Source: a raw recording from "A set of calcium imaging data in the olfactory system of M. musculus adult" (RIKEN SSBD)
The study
In vivo two-photon GCaMP imaging of sensory neurons, their axon terminals in glomeruli, and mitral/tufted cells. The collection was made to compare activity during nasal airflow (natural breathing, artificial sniffing or continuous flow) and during odors at several dilutions.

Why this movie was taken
It is one trial of many, here with valeraldehyde 1:100 (inferred from the file label) for 12 s in a tracheotomized mouse under artificial sniffing, one cycle per 0.6 s (inferred). GCaMP3 brightens when calcium rises; the signal is taken to be mitral/tufted dendrites in glomeruli (inferred). Both panels show the same 437 x 24 µm strip. Top: gray fluorescence. Bottom: dF/F against the 48-53 s mean: black no change; red, yellow, white increasing; blue, cyan decreasing. There are 263 frames, 0.106 s apart, each the mean of 3 scans, from 48.0 to 75.8 s of an 81 s recording. Odor onset is inferred at about 55 s, so the end would be near 67 s; no stimulus or breathing trace exists. Blurring, the unsubtracted detector offset and the lack of motion or bleaching correction limit fine detail and exact amplitudes.

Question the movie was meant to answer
Does calcium in this strip change around the odor exposure, and if so where, when and in which direction, and does it vary with the sniff cycle?

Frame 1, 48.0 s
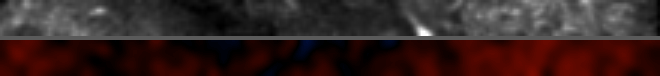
The strip probably crosses two or more glomeruli of the olfactory bulb, where sensory axons that share one odorant receptor excite the apical dendritic tufts of mitral and tufted cells. The GCaMP3 here is taken to be in those tufts, so brightening would report calcium entering as synaptic input and spikes depolarize the dendrites. In other work, periglomerular and short-axon cells inhibit these tufts, so an odor can raise calcium in one glomerulus and lower it in its neighbor. Sensory neurons also respond to the pressure of airflow, so artificial sniffing alone can drive the circuit rhythmically. Valeraldehyde, expected near 55 s, will test what odor adds to that drive.

For now the bulb is at its pre-odor baseline. Mottled neuropil at both ends of the strip fits two tuft-filled glomerular regions, separated by dimmer tissue; the very bright tapered structure beside one of them is probably a labeled dendrite or part of a cell body. Calcium signal sits slightly above the 48–53 s mean in both neuropil regions, most evenly in the one beside that bright structure, and near or just below the mean between them. This could be a sniff-driven peak or the start of a slow decline, including bleaching; one frame cannot separate these.

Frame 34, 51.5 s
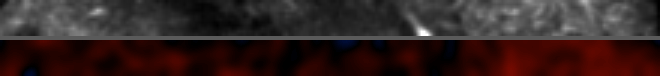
The bulb is already being driven rhythmically before odor. Calcium in the tufts beside the bright tapered process swings between about 8% below and 10% above the 48–53 s mean every 0.6 s, the inferred sniff period, with peaks near 48.5, 49.2, 49.8, 50.3, 51.0 and 51.6 s. The opposite neuropil keeps the same period at about half the size. Each artificial inhalation therefore probably sends an axonal volley into both glomerular regions, and calcium is cleared between volleys. Without odor, pressure on the sensory neurons is the likely drive: in other work their mechanosensitivity is thought to be the main source of breathing-locked activity in the bulb (PMC8007577).

The opposite region peaks about 0.1 s before the tufts beside the process. Such a fixed lag suits glomeruli whose sensory neurons respond at different phases of the airflow, while the tissue between them shows at most a very weak rhythm. Neither region drifts clearly away from its mean, so bleaching is not shaping this baseline.

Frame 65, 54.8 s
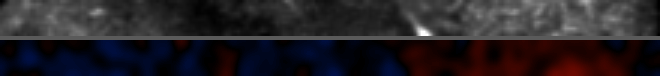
The tufts of both glomerular regions go on following the sniff, with no slow change. Those beside the bright tapered process peak 5–12% above their mean near 52.1, 52.8, 53.4, 53.9 and 54.6 s and fall 8–10% below it between these peaks. The opposite neuropil repeats the same cycle at about half the size and about 0.1 s earlier. The tissue between stays nearest its mean, so the whole field is not simply moving in and out of focus.

The steadiness of the rhythm says that airflow drive, calcium clearance and local inhibition are balanced from one sniff to the next. The lag between the regions persists, as expected if each glomerulus has its own preferred airflow phase.

The tufts beside the process are slightly above their mean at 54.8 s, on the falling side of the 54.6 s peak. That is within the airflow cycle and is not yet evidence of a valeraldehyde response, although the inferred onset is near.

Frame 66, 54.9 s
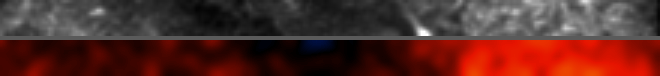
The tufts beside the bright tapered process take on calcium abruptly: within one 0.106 s step their signal goes from 5% to 30% above the 48–53 s mean, over twice any earlier peak. The rise fills this neuropil almost evenly and drops off sharply near the process, while the fine texture stays in place as it brightens, so tissue motion is an unlikely cause. Such a fast, shared, bounded rise fits a synchronized volley from sensory axons onto the tufts of one glomerulus. In other work, glutamate spillover and gap junctions help sister mitral/tufted cells depolarize together.

The opposite neuropil shifts from slightly below its mean to slightly above it, also earlier in the cycle than before, and the tissue between stays near it.

The timing points to odor rather than airflow. The tufts beside the process last peaked at 54.6 s, so the sniff rhythm alone should put them at a trough now, about 8% below their mean. A first arrival of valeraldehyde is therefore probable, though nothing here reports the stimulus itself.

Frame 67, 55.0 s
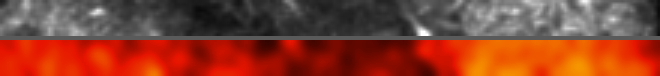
The opposite glomerular region has now joined the response. Its tufts go from 8% to about 29% above the 48–53 s mean in one 0.106 s step, while those beside the tapered process climb to 48% and remain the strongest. The neuropil texture brightens in place in both regions, so calcium entry is more likely than tissue motion.

The second region lags by about one frame, reversing the order of the airflow rhythm, in which it led by about 0.1 s. Its sensory axons may fire later in the same inhalation, as receptors of lower affinity would. Alternatively, both inputs began together and the weaker one took longer to lift slow GCaMP3 above baseline. The tissue between rises least and unevenly, probably through sparse dendrites or blurred light from the tufts.

The drive thus reaches more than one glomerulus. Such broad recruitment suits a concentrated odor, and the reversed order and unusual size argue against an ordinary airflow volley. This is still within one sniff, so it does not yet show how long the drive lasts.

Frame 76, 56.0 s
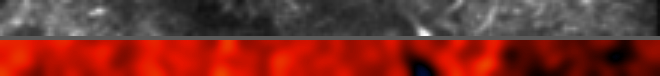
The strip's glomerular tufts now follow different time courses. Those beside the tapered process hold a plateau near 53% above their mean from 55.1 to 55.5 s without the dip that airflow used to bring, then fall steeply to about 13% by 56.0 s. The burst outlasts one inferred sniff, so it is more than a single airflow volley. So rapid a fall suggests that their drive has largely stopped, through local inhibition, silenced axons or both.

The opposite region peaks near 55.1 s, dips to half that level at 55.4 s, peaks again at 55.7 s and is still raised at 56.0 s. The 0.6 s spacing matches its pre-odor rhythm, so airflow probably paces odor delivery to these tufts.

The tissue between splits at 55.4 s: one part dips with the opposite region while the other climbs to its own peak across a sharp border, probably marking a third glomerulus.

At 55.2–55.6 s a curved process, probably a mitral/tufted dendrite, brightens above its neighbors and outlasts them. The tapered process's base does not rise with them, so this is not a general brightening.

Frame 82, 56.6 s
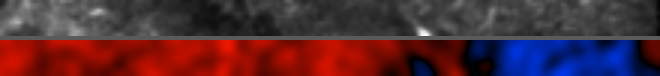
The tufts beside the tapered process pass from excitation into suppression. Their calcium crosses below the pre-odor mean in patches by 56.2 s and sinks steadily to about 13% below it by 56.6 s, lowest in the core of the region and last near the process. The texture dims in place while tissue just beyond both borders stays raised, so general bleaching or motion is unlikely to explain it. These tufts were driven by every sniff before odor, so losing that drive could by itself take them below their mean. Lateral inhibition through periglomerular or short-axon cells, or inhibition following their own strong burst, is also possible. In other work, suppressed mitral/tufted calcium was very rarely seen in glomeruli whose glutamate input was excited (PMC8059884), which favors a share for lost input.

The opposite glomerular region peaks again at about 56.3 s, 0.6 s after its previous peak, then declines but stays above its mean. Its sharp border with the middle region, which has no matching peak, supports a separate middle glomerulus.

Suppression persisting through the neighbor's peak is more than a shared airflow trough, and favors odor-shaped activity, though the odor's timing remains inferred.

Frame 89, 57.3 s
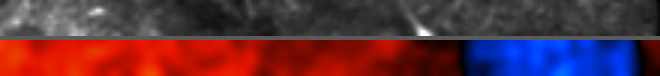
The opposite glomerular region follows the sniff while the tufts beside the tapered process sink without a clear rhythm. The opposite tufts peak near 56.9 s at about 37% above their mean, fall to 19% at 57.2 s and are rising again at 57.3 s. Successive peaks at 55.7, 56.3 and 56.9 s keep the 0.6 s period seen before odor, but the swings are now more than twice as large. Each inhalation therefore probably delivers a fresh axonal volley carrying odor, with calcium cleared between volleys. The middle region swings much less across a sharp border, so whole-tissue motion is an unlikely cause.

The suppressed tufts sink from about 13% to 20% below their mean, and their fall slows by 57.2–57.3 s. The patches nearest the tapered process lag and stay shallower. The large airflow swings these tufts had before odor are missing, so the sniff-by-sniff drive itself has stopped reaching them effectively. Silent sensory axons, inhibited transmitter release or inhibition of the tufts could each do this. Opposite responses under shared airflow further favor an odor effect.

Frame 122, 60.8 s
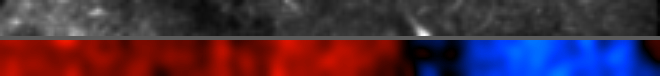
Suppression of the tufts beside the tapered process has become a steady state, while the opposite glomerular region keeps responding to every sniff. The suppressed tufts settle from about 20% to 25% below their pre-odor mean, and their airflow rhythm is nearly abolished: swings of about 8% before odor are now under 1%. The little that remains follows the timing of the opposite tufts, so it is probably blurred light from neighbors. Sustained loss of axonal input or tonic inhibition could maintain this; the near-plateau does not look like progressive bleaching. Tissue around the process's base slips from slightly above its mean to patches below it.

The opposite tufts peak every 0.6 s, at 35–39% above their mean through 60.5 s, and fall to 16–19% between peaks. Their response does not fade over about six volleys, so neither sensory adaptation nor growing inhibition is visible here.

The middle region stays 10–20% raised with a much smaller rhythm that rises about 0.1 s before its neighbor's. It can therefore match or exceed that neighbor at the neighbor's troughs, as at 60.8 s. Its own phase and size support a separate glomerulus.

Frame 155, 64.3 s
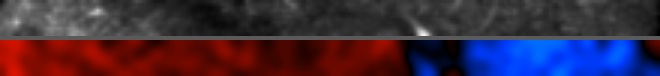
The suppressed glomerulus beside the tapered process holds a stable low state. Its tufts stay about 24–25% below their pre-odor mean, with the same patches lowest each time, about 8 s (some 13 inferred sniffs) after they first crossed it. Their calcium barely deepens while the other regions remain raised, which argues further against bleaching and fits lost input or continuous inhibition. The fixed patches probably mark where responsive tufts are densest.

The opposite tufts still answer every sniff, but the response begins to fade. Peaks reach about 39–41% above their mean at 61.0 and 61.7 s, then only 29–34% from 62.2 to 64.0 s, and the troughs between them sink from 17–20% to about 12%. Peaks and troughs falling together suggest a weaker drive rather than slower clearance. Sensory adaptation or growing inhibition could cause it. The decline is modest and needs no change in airflow.

The middle region stays about 15% raised with its small, slightly earlier rhythm, and changes less over these sniffs. This supports separate drives.

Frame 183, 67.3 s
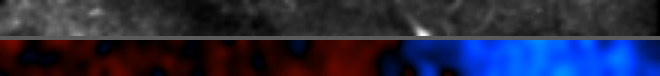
The excited glomerular tufts keep answering each sniff and then lose their drive, while the suppressed glomerulus stays low. The opposite region peaks at 28–31% above its mean near 64.6, 65.3, 65.8 and 66.4 s, so its gradual fading has nearly leveled off. The next peak, at about 67.0 s, is only 13%, and by 67.3 s the tufts are 4% above their pre-odor mean, lower than any earlier trough of the response. One volley shrinking by half and a collapse right after it look like odor leaving the airstream, since airflow alone gave these tufts only small swings. The 12 s from first response to this failure match the inferred exposure, so loss of valeraldehyde drive is the likely cause.

The middle region falls with it, from about 15% to 5% above its mean, so both excited regions lose drive together.

Suppression beside the tapered process shows no release and even deepens slightly to about 27% below the mean, as its surroundings also sink. Some of that small drop may be less blurred light from excited neighbors. Inhibition or lost input therefore outlasts the neighboring excitation.

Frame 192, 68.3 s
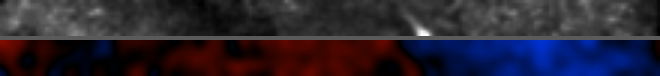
The suppressed glomerulus beside the tapered process is being released. Its tufts hold their low calcium through 68.0 s, about 12 s after they first fell below the pre-odor mean, then rise from 28% to about 12% below it by 68.3 s. The fine neuropil texture brightens in place across most of the region while the process stays steady, so a focus shift is unlikely. The tufts remain below their mean, lowest near the center. Such a fast, shared rise after a long plateau suggests that axonal input has returned or inhibition has lifted, probably with an inhalation; it also rules out bleaching as the main cause of the low signal.

The opposite tufts stay within about 5% of their mean for more than one inferred sniff, with faint peaks at 67.6 and 68.2–68.3 s. Only a weak airflow rhythm is left there, as expected if valeraldehyde drive has gone. Release comes nearly 1 s after that loss. That order would fit if the opposite glomerulus helped sustain the inhibition, but odor clearance could free both regions on different schedules. The middle region stays modestly raised, so its activity alone does not maintain the suppression.

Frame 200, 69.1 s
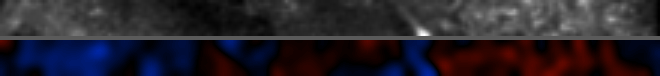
The glomerulus beside the tapered process escapes suppression in pulses. Its tufts relapse after the small rise at 68.3 s to 18% below their pre-odor mean near 68.6 s, climb to about 17% above it at 68.9–69.0 s, and fall partway back by 69.1 s. Calcium rises across nearly the whole region with its texture in place, fitting a synchronized axonal volley onto the tufts. The peaks are about one inferred sniff apart, so airflow drive is probably returning, the second volley carrying stronger input or meeting less inhibition. The second peak is above every pre-odor airflow peak, which stayed within 12%, so this may be more than recovery. The overshoot could be rebound, but one peak cannot show that.

The opposite tufts fall about 5% below their mean, return to it near 68.9 s and sink again, a weak airflow rhythm whose average has dropped below the pre-odor level. Sensory adaptation, inhibition from the recovering glomerulus or bleaching could contribute. The middle region holds its calcium through the shared dip at 68.6 s, then fades toward its mean, again behaving separately.

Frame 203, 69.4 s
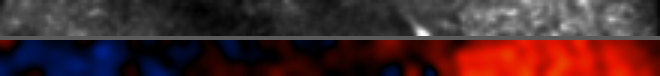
The glomerulus beside the tapered process now fires far beyond recovery. Its tufts fall back to around their pre-odor mean at 69.2 s, begin rising at 69.3 s, then jump to nearly 30% above it at 69.4 s. The jump fills nearly the whole region in one 0.106 s step and stops sharply near the process, while the neuropil texture brightens in place, so calcium entry during a synchronized volley is likelier than motion.

The troughs near 68.6–68.7 and 69.2 s are about one sniff apart, and each rise since 68.3 s has been larger, so airflow probably paces a growing response. This strengthens the case for an overshoot: post-inhibitory rebound is possible. Alternatively, falling valeraldehyde may release sensory axons from depolarization block. In other work, sensory neurons can fall silent after a burst when sustained depolarization inactivates their spikes, most readily in mice lacking olfactory marker protein (PMC7198493); whether valeraldehyde does this here is a guess, but it could also explain the brief excitation at onset.

The opposite tufts stay mostly below their mean and the middle region rises only faintly, so the drive is largely specific to this glomerulus.

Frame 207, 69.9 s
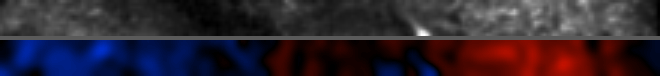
The glomerulus beside the tapered process peaks and then clears much of its calcium within one inferred sniff. Its tufts reach their highest level of the rebound, about 41% above the pre-odor mean, at 69.5 s, then fall in every frame to about 13% by 69.9 s. The rise took about 0.2 s and the fall at least 0.4 s, as expected if a brief axonal volley ends and calcium extrusion and slow GCaMP3 unbinding set the decay. The margin farthest from the process reaches its mean first, while the core stays raised, probably because responsive tufts are denser there.

Peaks near 68.3, 69.0 and 69.5 s, each larger than the last, strengthen the case for airflow pacing. They do not separate post-inhibitory rebound from recovery of axonal input.

The opposite tufts sink from about 3% to 8% below their mean, a trough of the small sniff rhythm they still show. Their whole cycle now lies below the pre-odor mean, while the middle region stays faintly raised. That difference argues against uniform bleaching; lateral inhibition from the rebounding glomerulus or adapted sensory input is possible.

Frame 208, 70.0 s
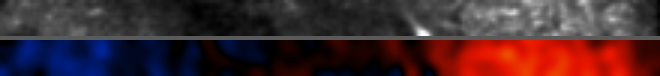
The rebounding glomerulus receives another volley before its calcium has cleared from the last one. Its tufts go from about 13% to 29% above their pre-odor mean in one 0.106 s step. The far margin, which had just emptied to its mean, rises with the core, and the neuropil texture brightens in place, so calcium entry is likelier than motion. This jump comes about 0.6 s after the one at 69.4 s, as airflow pacing predicts. The troughs have also climbed, from well below the mean at 68.7 s to near it at 69.2 s and above it at 69.9 s. Slow calcium clearance and GCaMP3 kinetics could produce that stacking, as could growing drive. Repeated volleys make a single rebound burst less likely, but inhibition-primed tufts answering each sniff remain possible.

The opposite tufts also turn upward, from about 8% to 5% below their mean. Airflow therefore still reaches both regions in the same sniff, but it lifts the opposite one only slightly and from a lowered baseline. The middle region stays near its mean.

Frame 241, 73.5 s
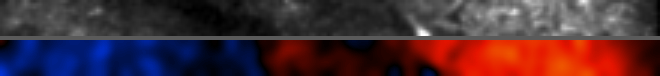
The glomerulus beside the tapered process has moved from a few rebound bursts to a sustained train of sniff-paced volleys. Its tufts peak every 0.6 s, at about 50% above their pre-odor mean at 70.2 s, 61% at 70.7 s, 67–69% from 71.3 to 72.5 s and 71% at 73.1 s, and fall to 24–38% between peaks. The swings are about twice their pre-odor size, and the troughs climb for a few sniffs and then level off, as expected if calcium entry and clearance come into balance. Both drive and baseline calcium therefore exceed the original airflow response.

This duration, some 4 s or seven inferred sniffs, makes a brief post-inhibitory rebound less likely. Falling valeraldehyde may be letting these sensory axons fire as they escape depolarization block; residual low odor or lasting disinhibition is also possible.

The opposite tufts stay 4–9% below their mean with a small rhythm about 0.1 s ahead of this one, the order seen before odor. The middle region wavers within a few percent of its mean. Uniform bleaching therefore explains little of the opposite region's decline; lateral inhibition or adapted input fits better.

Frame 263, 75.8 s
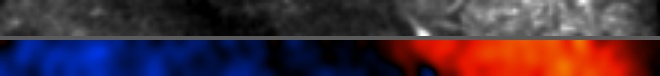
The glomerulus beside the tapered process ends in a steady train of airflow-paced volleys on a raised calcium level. Its tufts peak at 63–68% above their pre-odor mean near 73.7, 74.3, 74.9 and 75.6 s and fall to about 30–35% between peaks. The 0.6 s spacing is the inferred sniff period, and neither peaks nor troughs climb any longer, so each volley's calcium entry is balanced by clearance. The response has now lasted about 6 s since the rebound took hold. Persistent axonal firing, with or without residual odor, or lasting disinhibition could sustain it.

The opposite tufts keep a small rhythm, about 0.1 s ahead, around a mean that sinks to 7–10% below baseline. The two regions rise and fall almost together, which fits common airflow and gives no sign of sniff-by-sniff inhibition between them. Slower inhibition or adapted input remains possible. The middle region drifts only from faintly raised to slightly below its mean, so general bleaching can account for little of the opposite region's loss.

The middle region's own excitation has probably ended. The other two do not return to their baseline state before the movie stops.

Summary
Sensory axons excite mitral/tufted tufts within glomeruli, while local interneurons can suppress them. This strip probably crosses two glomerular regions with a smaller third between them, each with its own GCaMP3 calcium time course.

Before 54.8 s both main regions already followed the inferred 0.6 s sniff, by about 8% around the mean beside the tapered process and 4% opposite, the opposite one leading by about 0.1 s. At 54.9–55.0 s both rose sharply, first and most strongly beside the process, at a moment when airflow alone predicted a trough. Those tufts reached about 55%, fell below baseline by 56.3 s and stayed about 20–28% below it until 68.0 s, their rhythm almost abolished. The opposite tufts meanwhile peaked with every sniff, at 35–42% until about 61.7 s and 28–31% by the end, and lost this response at 67.0–67.4 s.

The suppressed tufts then recovered in growing pulses (68.3, 69.0 and 69.5 s) and fired with every sniff at 60–70% to 75.8 s, while the opposite region sank slightly below its mean. One odor exposure was therefore probably followed by opposite responses in neighboring glomeruli, which reversed after its inferred end. Lateral inhibition, lost axonal input or both could explain the suppression.

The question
Largely answered for when, where and which direction. Calcium clearly changes around the inferred exposure, in a direction that depends on place: both main regions rise at 55.0 s; the one beside the process is then suppressed for about 12 s while the other is excited; afterwards the signs reverse. Three further trials with the same odor repeat the sequence, including the onset within 0.2 s, the release near 68.0–68.4 s and the late excitation, so it is not chance or drift. Fixed texture, tissue shifts below 1 µm and opposite signs argue against motion or bleaching as the main cause.

Calcium varies with a 0.6 s cycle before, during and after odor, except in the suppressed glomerulus. The period matches the inferred sniff, but without a breathing trace the exact airflow phase is unknown. Without an odor trace or a no-odor trial, valeraldehyde as the cause is strongly suggested, not proven.

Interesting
1. Excitation beside the tapered process outlasts the inferred odor end by over 8 s and follows brief onset excitation and long suppression. Sensory axons may enter and leave depolarization block; such silencing after a burst occurs in sensory neurons, most readily without olfactory marker protein (PMC7198493). Inhibition may instead rebound. The sequence is clear and repeatable, its cause uncertain. Lower dilutions should weaken either mechanism, so imaging axon terminals, with and without GABA receptor blockers, is the better test: silent terminals would point to block.

2. Suppression removes the airflow response itself. Swings of about 8% before odor fall below 1%, and the remainder has the timing of the opposite tufts, so it is probably blurred light; swings return at about 17% afterwards. Odor thus gates the airflow drive in this glomerulus. Confidence is high that the rhythm is lost and low about where. In other work, suppressed mitral/tufted calcium was very rarely seen in glomeruli with excited glutamate input (PMC8059884), so lost input deserves weight. Imaging glutamate and calcium together would test it.

3. The opposite region ends about 7–10% below its pre-odor mean while its neighbor is active. The middle region stays near its mean, and the opposite region's brightness is back up when the next trial begins in the trials compared, so bleaching is unlikely to be the main cause. Slow lateral inhibition or adapted input remains; confidence between them is low. No-odor controls and optogenetic activation of the active glomerulus's axons alone would discriminate.

